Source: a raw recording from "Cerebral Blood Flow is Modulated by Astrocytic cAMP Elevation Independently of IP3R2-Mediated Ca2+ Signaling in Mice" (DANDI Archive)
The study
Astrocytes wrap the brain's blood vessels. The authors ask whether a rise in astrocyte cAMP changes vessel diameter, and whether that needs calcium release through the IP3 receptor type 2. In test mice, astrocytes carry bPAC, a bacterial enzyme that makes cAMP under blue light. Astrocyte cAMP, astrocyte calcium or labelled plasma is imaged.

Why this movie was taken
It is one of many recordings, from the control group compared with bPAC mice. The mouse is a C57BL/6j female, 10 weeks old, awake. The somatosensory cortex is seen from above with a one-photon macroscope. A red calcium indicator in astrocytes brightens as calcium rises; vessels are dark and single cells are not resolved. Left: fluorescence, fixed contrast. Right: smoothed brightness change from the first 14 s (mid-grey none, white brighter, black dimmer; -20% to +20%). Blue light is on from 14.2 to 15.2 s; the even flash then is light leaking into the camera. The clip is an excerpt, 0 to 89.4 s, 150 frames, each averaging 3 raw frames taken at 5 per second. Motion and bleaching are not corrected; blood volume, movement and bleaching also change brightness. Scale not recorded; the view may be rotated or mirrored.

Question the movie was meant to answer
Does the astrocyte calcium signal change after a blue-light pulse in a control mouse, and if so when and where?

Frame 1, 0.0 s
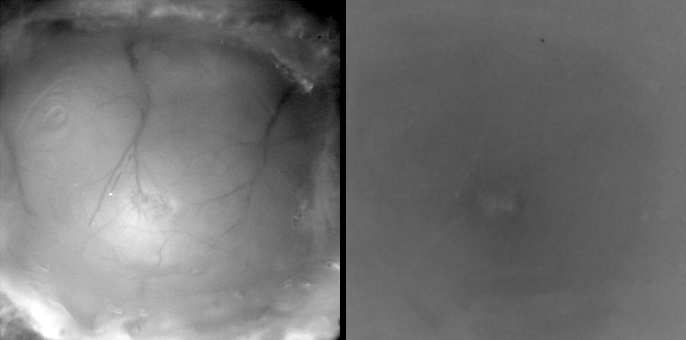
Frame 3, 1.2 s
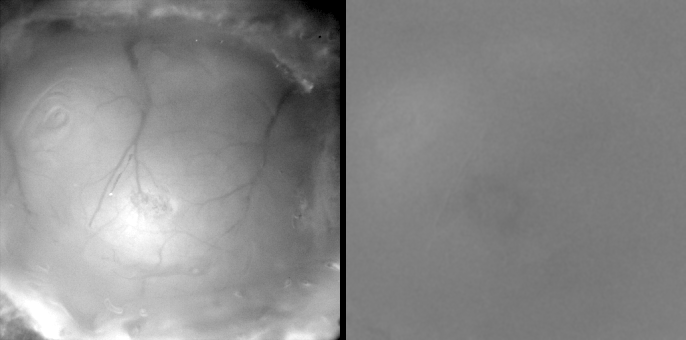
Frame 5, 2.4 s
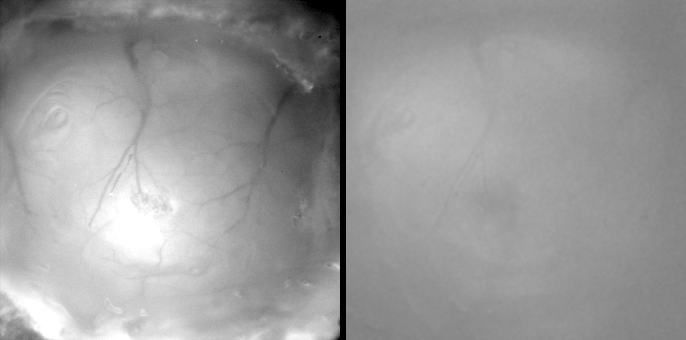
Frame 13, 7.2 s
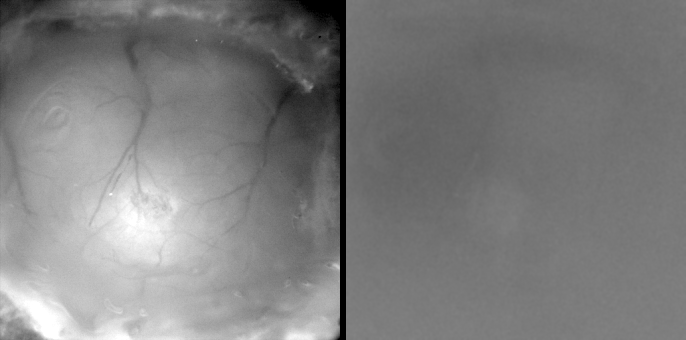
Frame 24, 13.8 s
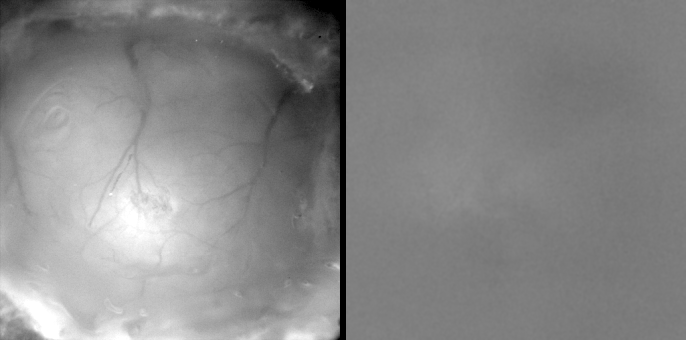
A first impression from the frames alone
Each cortical event runs in the same regional order: the ring side rises and falls first, the patch territory follows. In the frames, the ring side leads the rises near 2.4, 51 and 64.8 s and the falls near 7.2, 57.6 and 71.4 s. Tissue by the patch trails in both directions, so the whole event is shifted in time rather than only decaying slowly. The order exists before the pulse, so the light does not cause it. Inference: an arousal signal such as noradrenaline may reach or recruit astrocyte territories at different times, or local blood supply may differ. The background does not explain a fixed spatial sequence.

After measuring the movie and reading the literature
Brain glow rises and fades in regional order
In four awake recordings from three control mice, the slow brightenings of the astrocyte calcium signal that we timed rose and faded a few tenths of a second earlier in one part of the imaged cortex than in another, but blood-volume changes could produce the same lag.

The test that would settle the cause cannot be run here: no movie has a haemoglobin channel, a calcium-insensitive fluorophore, a noradrenaline sensor or behaviour.

Awake control mice show slow, field-wide brightenings of the red astrocyte signal, probably linked to movement or arousal (inference). The first reader saw that tissue by the ring leads and tissue by the mottled patch trails, in rises and in falls.

A regional order is there. In this movie the patch trails the ring in 10 of 10 timed edges, usually by 0.2-0.6 s and once by 1.7 s, and unclipped left-panel pixels agree. Early and late zones chosen from other edges keep their order in 25 of 25 left-out edges across four awake movies from three control mice, although I picked the larger events by hand. Motion, the light leak and synthetic zero-lag events do not reproduce it. It precedes the pulse. The bPAC movie shows it too weakly to count, and the anaesthetised movie has no events.

The wording needs narrowing. The patch is last here but not in the second movie of the same mouse, where it is later than the right side in only 2 of 6 edges. The ring is ahead of the right side at half-height in 16 of 16 edges, but lower on two rises the right leads. The event is not simply shifted: the ring-patch gap grows from 0.1 to 1.1 s up the first rise, though it shrinks in the 12 s rise.

That shape matters. If blood volume rises after calcium and dims one region more, that region will rise early and fall early. A 20-30% delayed subtraction does this, so leading in both directions cannot separate calcium from blood. Such a model predicts unseen halves of the recordings better than a pure delay in 7 of 8 tests, and vessel darkening follows brightening by 0.6-1.8 s. Against it, one test in this movie favours the delay, the vessel measure barely alters the lag map, and the 1.7 s lead is too long for it. Faster calcium kinetics in one region would fit as well; indicator load may add.

Averaging to 0.6 s treats all regions alike, but one-photon images sum calcium, blood and scatter, and that projection could have produced the order.

The source paper was not found; its record is silent. The nearest astrocyte paper, PMC4804173, calls induced surges virtually simultaneous across cortex; blood-volume waves with about one-second delays are known in sleep (PMC13408869). A repeatable sub-second order of spontaneous astrocyte surges was not found in print, and remains unproven as calcium.

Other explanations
(a) True regional difference in astrocyte calcium timing or kinetics (noradrenaline arrival, local sensitivity, local neural activity), about 30%. For: survives the vessel proxy; similar maps in three control mice; separate early ring-side step at 65 s. Against: a pure shift is the poorer model in 7 of 8 tests, though kinetics would fit; noradrenergic axons are broadly synchronous up to 4 mm (PMC10238096).
(b) Indicator load around the mottled patch slowing the signal, about 15%, as contributor. For: lag is locally high round the patch in 034 and 008; lag rises with brightness in all (beta 0.03-0.10 s per sd). Against: position explains at least as much in most movies; lower right is equally late; the patch is not last in 033.
(c) Scattered or out-of-window light, about 5%. For: the rim leads in some rises. Against: the order persists inside the window.
(d) Motion, readout or display, about 2%: tested, not large enough.
(e) Blue light: excluded as cause, since the order precedes the pulse.
RAW-DATA HANDLING. The 3-frame average (0.6 s) exceeds most lags, so lags are sub-frame interpolations; averaging is the same everywhere and cannot create a regional order, but blurs onsets. The excerpt (89 of 320 s) limits events. One-photon images sum depth, blood and scatter: this projection could have produced the lag.

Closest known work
Nearest: PMC4804173 (opened in passages): transcranial imaging of cortex-wide astrocyte surges in mice. Same kind of global event. It says tDCS-induced surges appeared virtually simultaneously at distant sites, with no travelling wave seen among cells; it differs in being induced and in reporting, in what I read, no sub-second lag map of spontaneous events. What is left as new is that map's repeatable order, if it is calcium.
PMC13408869 (opened in passages): widefield time-delay maps of blood volume, anterior leading by about 1 s in NREM sleep. Same kind of map; blood, asleep. Supports the vascular rival.
PMC12119086 (passages): haemodynamic occlusion in GFP mice, spatially heterogeneous; the confound.
PMC10238096 (passages): cortical noradrenergic axons broadly synchronous with local residuals; the candidate drive.
PMC11002016 (passages): single cortical astrocytes differ in threshold and timing; field under 1 mm.
PMC6981284 (passages): noradrenergic bursts coincide with astrocyte calcium rises; no regional order found.
PMC12462443 (passages): neuronal, astrocytic and BOLD timing compared between signals, not regions.

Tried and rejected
Motion, readout timing, noise and quantisation and display clipping rejected as the source. Event amplitude as main driver rejected (beta -0.034 to +0.006 s per sd). Vessel-contrast regression does not remove the lag, but the proxy is too weak to exclude blood. Rigid shift: worse than the two-term model in 7 of 8 held-out tests. My earlier statement that only the patch and lower right are constantly last was wrong: the patch is not last in 033. In the bPAC movie neither model generalises: for the second fit both are worse than no lag. Anaesthetised movie unusable as a negative control. Speed not computed; scale unknown.

